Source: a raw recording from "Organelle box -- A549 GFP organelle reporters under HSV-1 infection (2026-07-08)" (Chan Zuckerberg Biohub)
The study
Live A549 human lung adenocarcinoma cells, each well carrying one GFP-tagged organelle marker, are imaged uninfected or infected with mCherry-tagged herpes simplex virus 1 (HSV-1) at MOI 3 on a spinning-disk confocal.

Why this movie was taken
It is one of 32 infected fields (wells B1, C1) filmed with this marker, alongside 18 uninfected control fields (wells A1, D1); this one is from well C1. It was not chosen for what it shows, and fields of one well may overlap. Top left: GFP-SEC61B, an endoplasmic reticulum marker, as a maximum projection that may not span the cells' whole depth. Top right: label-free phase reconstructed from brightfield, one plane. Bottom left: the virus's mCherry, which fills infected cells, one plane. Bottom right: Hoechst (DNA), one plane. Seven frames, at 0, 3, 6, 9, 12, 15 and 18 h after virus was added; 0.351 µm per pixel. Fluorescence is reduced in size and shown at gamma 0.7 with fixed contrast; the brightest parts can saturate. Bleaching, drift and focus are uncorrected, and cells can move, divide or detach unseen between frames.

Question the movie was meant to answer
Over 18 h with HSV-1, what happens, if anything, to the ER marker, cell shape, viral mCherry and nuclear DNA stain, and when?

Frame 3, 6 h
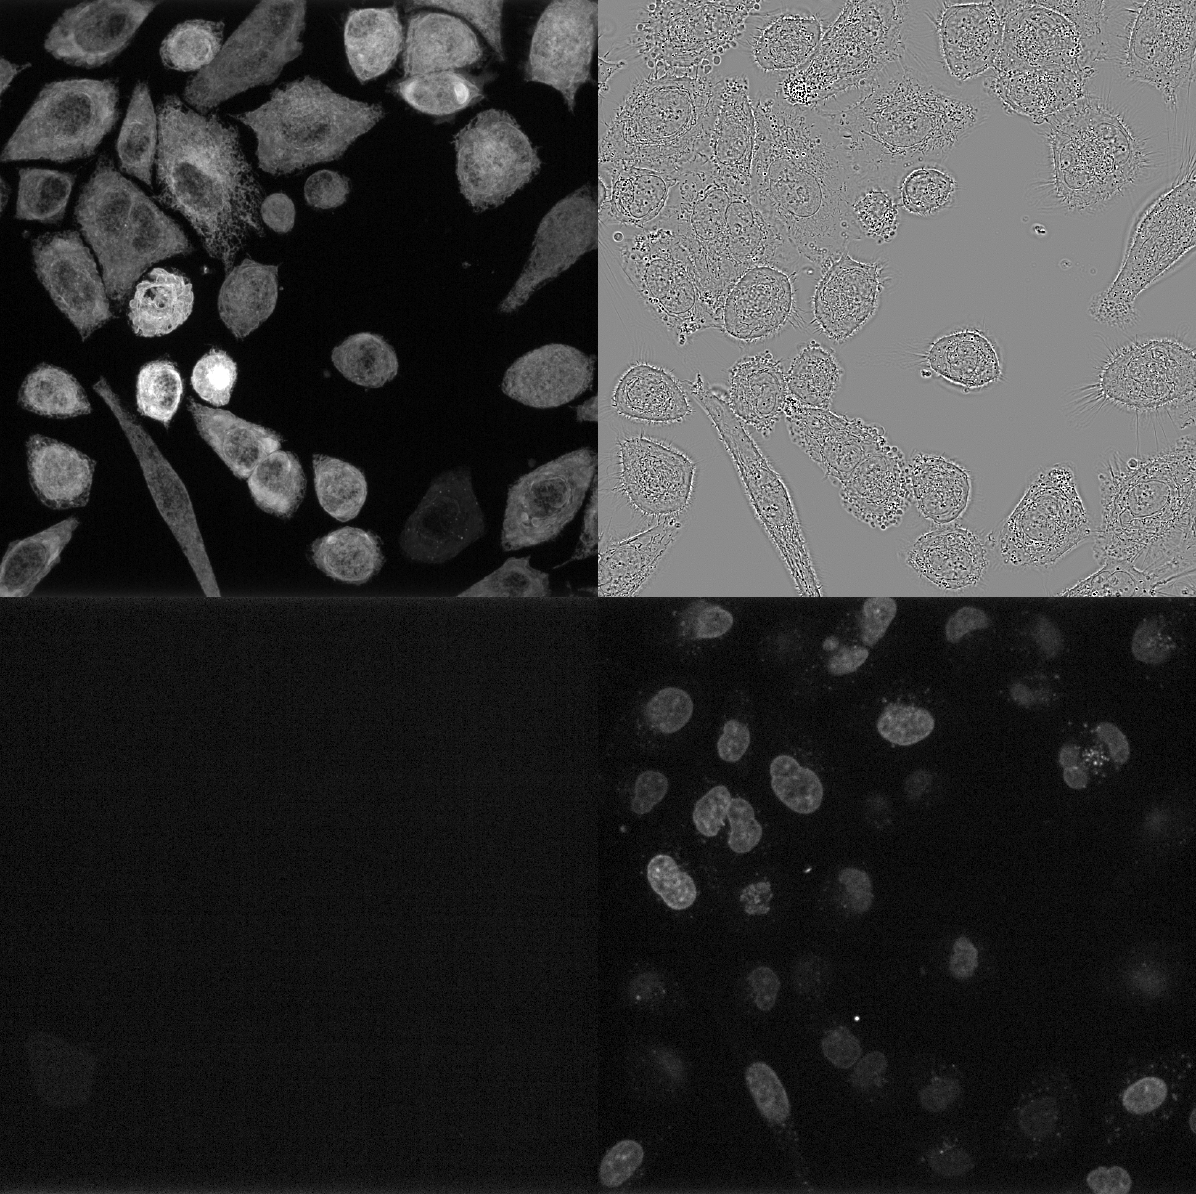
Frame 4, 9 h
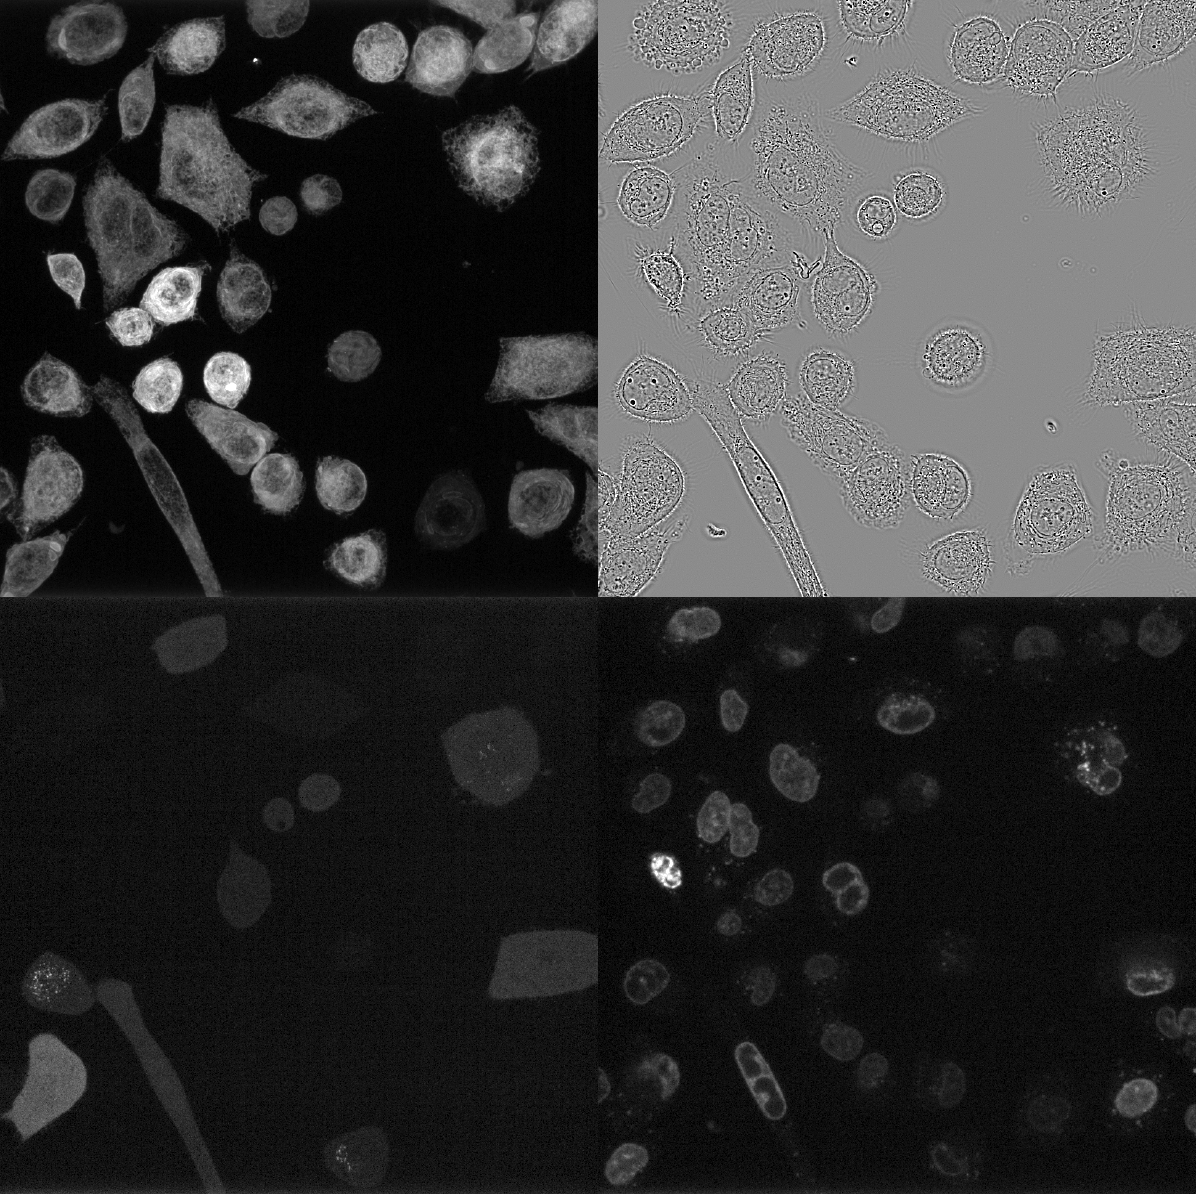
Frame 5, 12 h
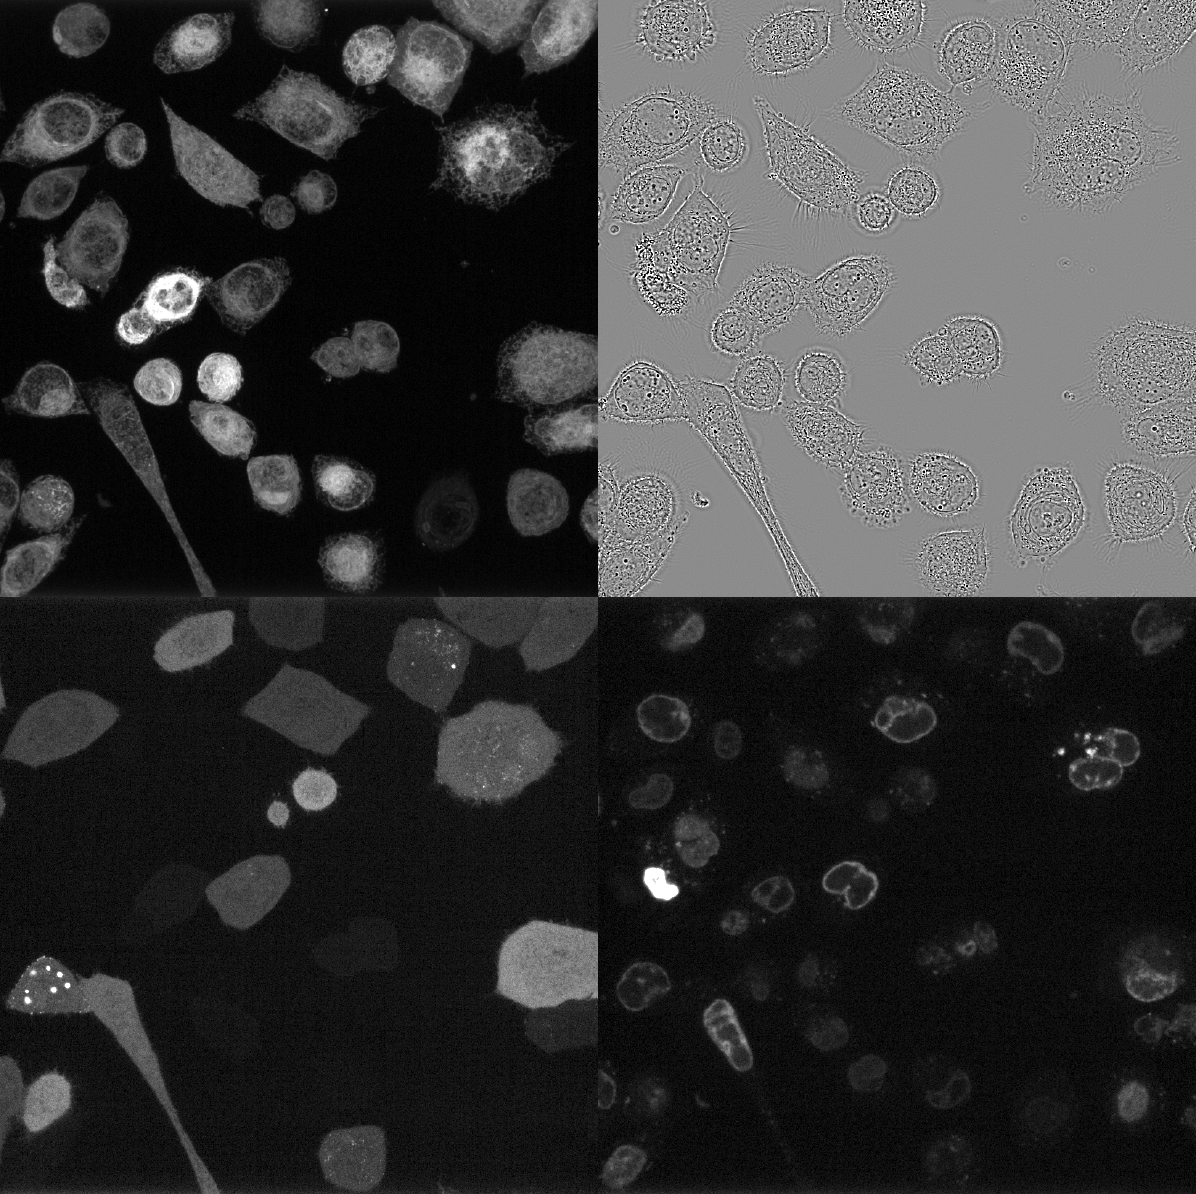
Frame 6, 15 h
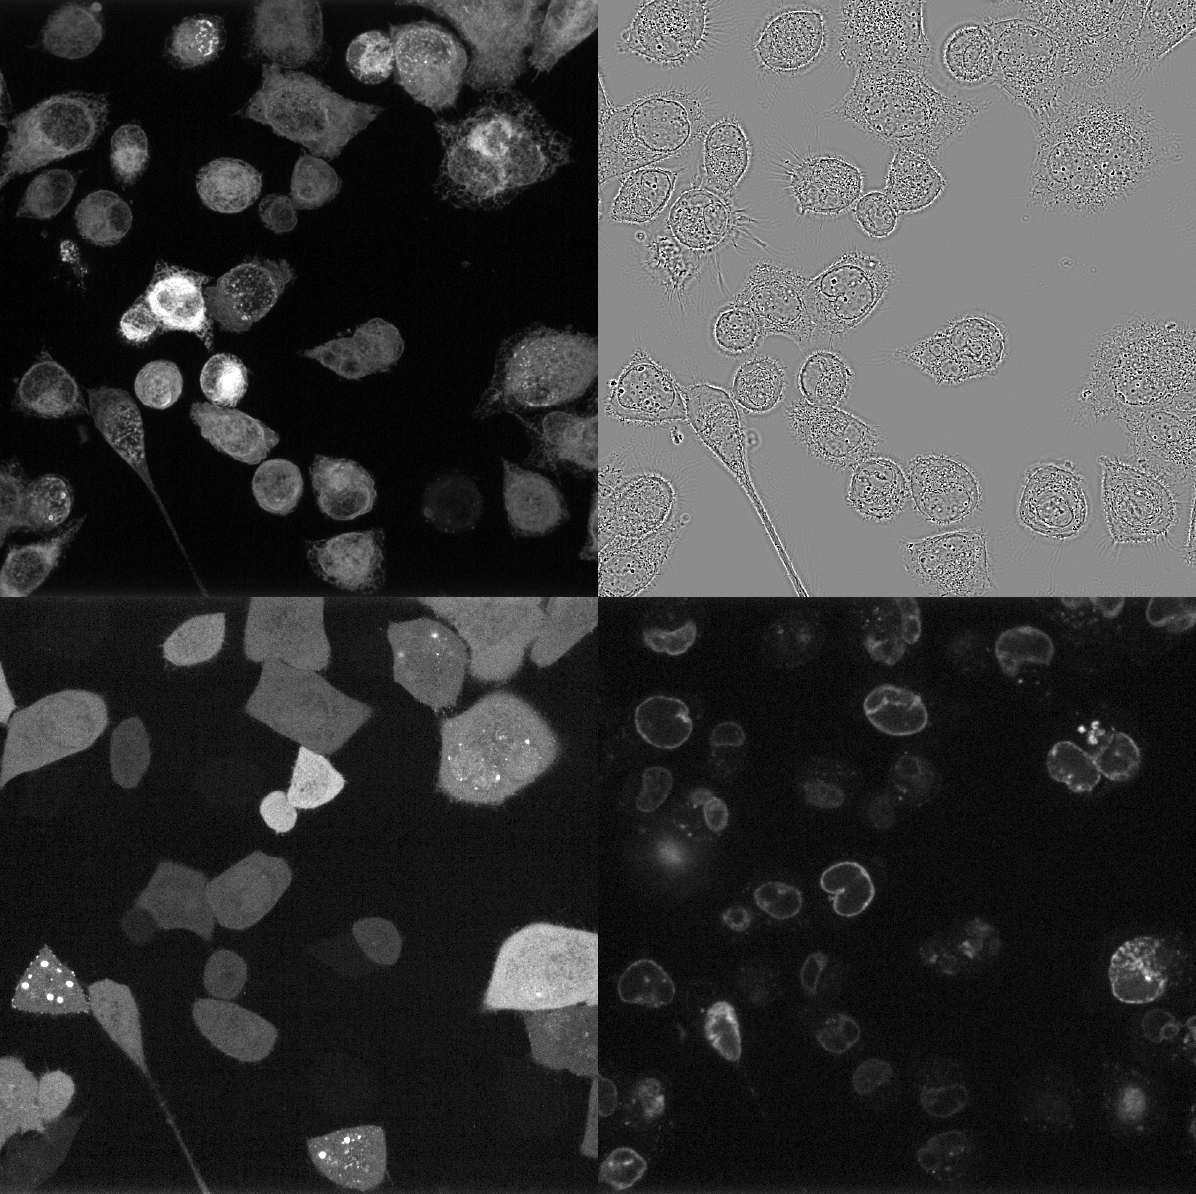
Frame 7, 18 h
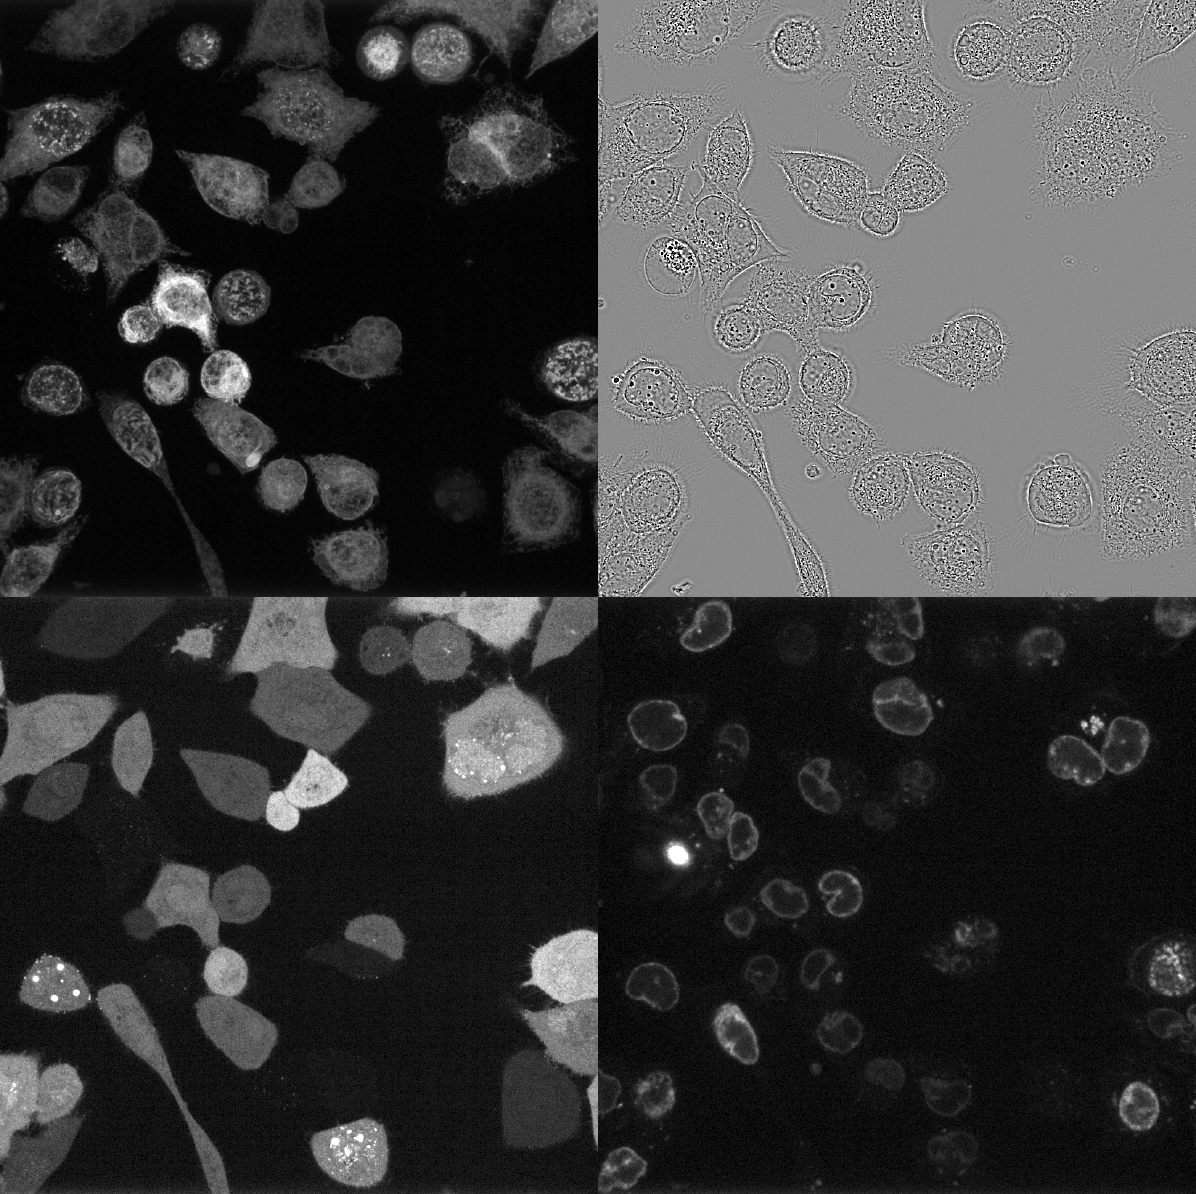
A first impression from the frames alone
Cells contract before detectable reporter, and some respread while infected. Seen: the footprint falls from about 60% at 3 h to 39% at 9 h, mostly in cells without visible mCherry. Later the larger cell of the small pair, the brightest-ER cell and several weakly positive cells flatten again. The notes say uninfected fields keep spreading. Known: HSV-1 rounding is usually treated as a progressive cytopathic effect. Inference: an early, transient adhesion or contractility response to entry, tegument proteins, immediate-early products or inoculum components may be separate from the late rounding of strongly positive cells.

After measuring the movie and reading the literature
Infected cells shrink early; a few spread again
In wells given herpes virus, lung cells pull in their edges, mostly between 3 and 9 hours and often before the viral red reporter can be seen, and 4 of 10 hand-picked cells later spread partly or fully again while the reporter brightened.

The controls that would decide the cause, mock or inactivated inoculum and blocked viral expression, are not in this dataset. What follows separates what is seen from what is inferred.

Seen: A549 cells given HSV-1 keep their shape for 3 h, then pull in. Covered area in this field falls from 61 % at 3 h to 40 % at 9 h and stays there. This holds in 4 of 4 infected fields and 0 of 2 uninfected fields, which fill in instead. Three thresholds agree and phase outlines become round, so projection or display cannot easily create it, though thin edges of the projected ER may exaggerate its size.

Seen: it starts before mCherry is visible. At 6 h 74 of 79 scored objects were dark, and 30 % of these were small and round, against 6 % earlier.

Inferred: rounding belongs to each cell's own infection, below the detection limit of a slowly maturing reporter. Four of 10 outlined cells stayed spread until 9 h, contracted at 12 h and became red at 12-15 h; five contracted by 6 h and were red by 9 h. The tenth, m, is ambiguous: fully round at 15 h, but below 70 % of its area in a clipped outline at 6 h. Scored by eye the order is strong (Spearman 0.95); by the plain rule it is about 0.59. Measurements against this reading: dark and red objects are equally compact at 9 h (p=0.95); the 12 dark objects left at 18 h are compact too; 3 of 39 tracked positions never turned red, one of them clearly rounding; one compact cell turned red only at 18 h. An entry or bystander effect, at least in a minority, is not excluded.

Respreading is real in a few cells, with no net recovery of the field. Both examples the first reader named involve cell division. Among the 10 outlined cells, 4 ended at least 1.5 times their smallest area and 2 came near their 3 h area; 6 did not hold a clear gain. The two best are binucleate, did not divide, and were strongly red with chromatin at the nuclear rim. Their single-plane mCherry outline enlarges as well, so the GFP projection alone does not explain it. The cells were chosen for clear edges, so 4 of 10 is not a rate. The cause is untested.

The record reports none of this. The nearest opened paper, PMC7948757, ties HSV-1 rounding to late gene expression in asynchronous cells and, in the passages read, shows no respreading. Early rounding with late flattening is cited for vaccinia. Early rounding is ordinary cytopathic effect; what is left is respreading of a few infected cells.

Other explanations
1. Entry, tegument or inoculum response separate from viral expression: about 20 %. For: dark compact cells, equal compactness of negative and positive objects at 9 h, cells that never turn positive. Against: no contraction by 3 h in 4 of 4 infected fields; 4 of 10 cells contract only at 12 h. Late entry is possible because the record does not say whether inoculum was removed or controls had mock inoculum.
2. Secreted factor or loss of neighbours acting on bystanders: about 12 %. Same evidence for; no test here separates it.
3. Mitotic rounding and daughter respreading: true for both named examples. As cause of the field-wide fall under 3 %. Cells A, a and m keep two nuclei throughout and were not seen to divide; a division between frames is not excluded for E.
4. Display, projection or threshold artefact as the main cause: about 3 %. Three thresholds agree, phase rounds, controls imaged alike expand. Thin ER edges falling below threshold could exaggerate the size of the fall.
Remainder: mixtures of these.

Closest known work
Nearest opened: PMC7948757 (passages), ICP0/gC timestamp HSV-1 in human fibroblasts, MOI 3. Same: asynchronous infection and rounding tied to each cell's stage. Differs: rounding starts when late gC appears and cells are rounded at the last stage; no cell respreading in the passages read.
PMC6249643 (opened, passages): HSV-1-GFP in HeLa, MOI 10, CPE from 8-10 h. Cites early rounding and late flattening for vaccinia (Schramm 2006, not opened) and reports volume oscillation for vaccinia but not HSV. Nearest shape sequence, different virus.
PMC5215335 (opened, passages): pUL7-pUL51 stabilises focal adhesions; mutants round faster. No live contract-respread course in passages read.
PMC5671993 (opened, passages): HSV-1 expression onset varies by more than 3 h between cells. Shape not addressed in passages read.
PMC5086611, PMC7694389 (abstracts only): alphaherpesvirus US3 alters actin.
Left as new: partial or full respreading of some HSV-1-infected, reporter-bright cells (4 of 10 outlined).

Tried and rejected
Automatic watershed areas of tracked cells split and merged cells, so a check areas were discarded and only its reporter values kept; hand outlines replaced them for 10 cells, some clipped at 3-9 h (F, G, m, A). Phase-texture footprint was near saturated in several fields and jumped in the main field (89 % at 6 h), so it does not confirm the fall; phase was judged by eye. Positive-versus-negative area at single times showed no difference at any time; this counts against a reporter-linked difference but cannot test order, as most cells later turn positive. The Spearman 0.95 depends on one cell scored by eye (0.59 by the plain rule). Ten searches of titles and abstracts found no HSV-1 contract-respread paper.

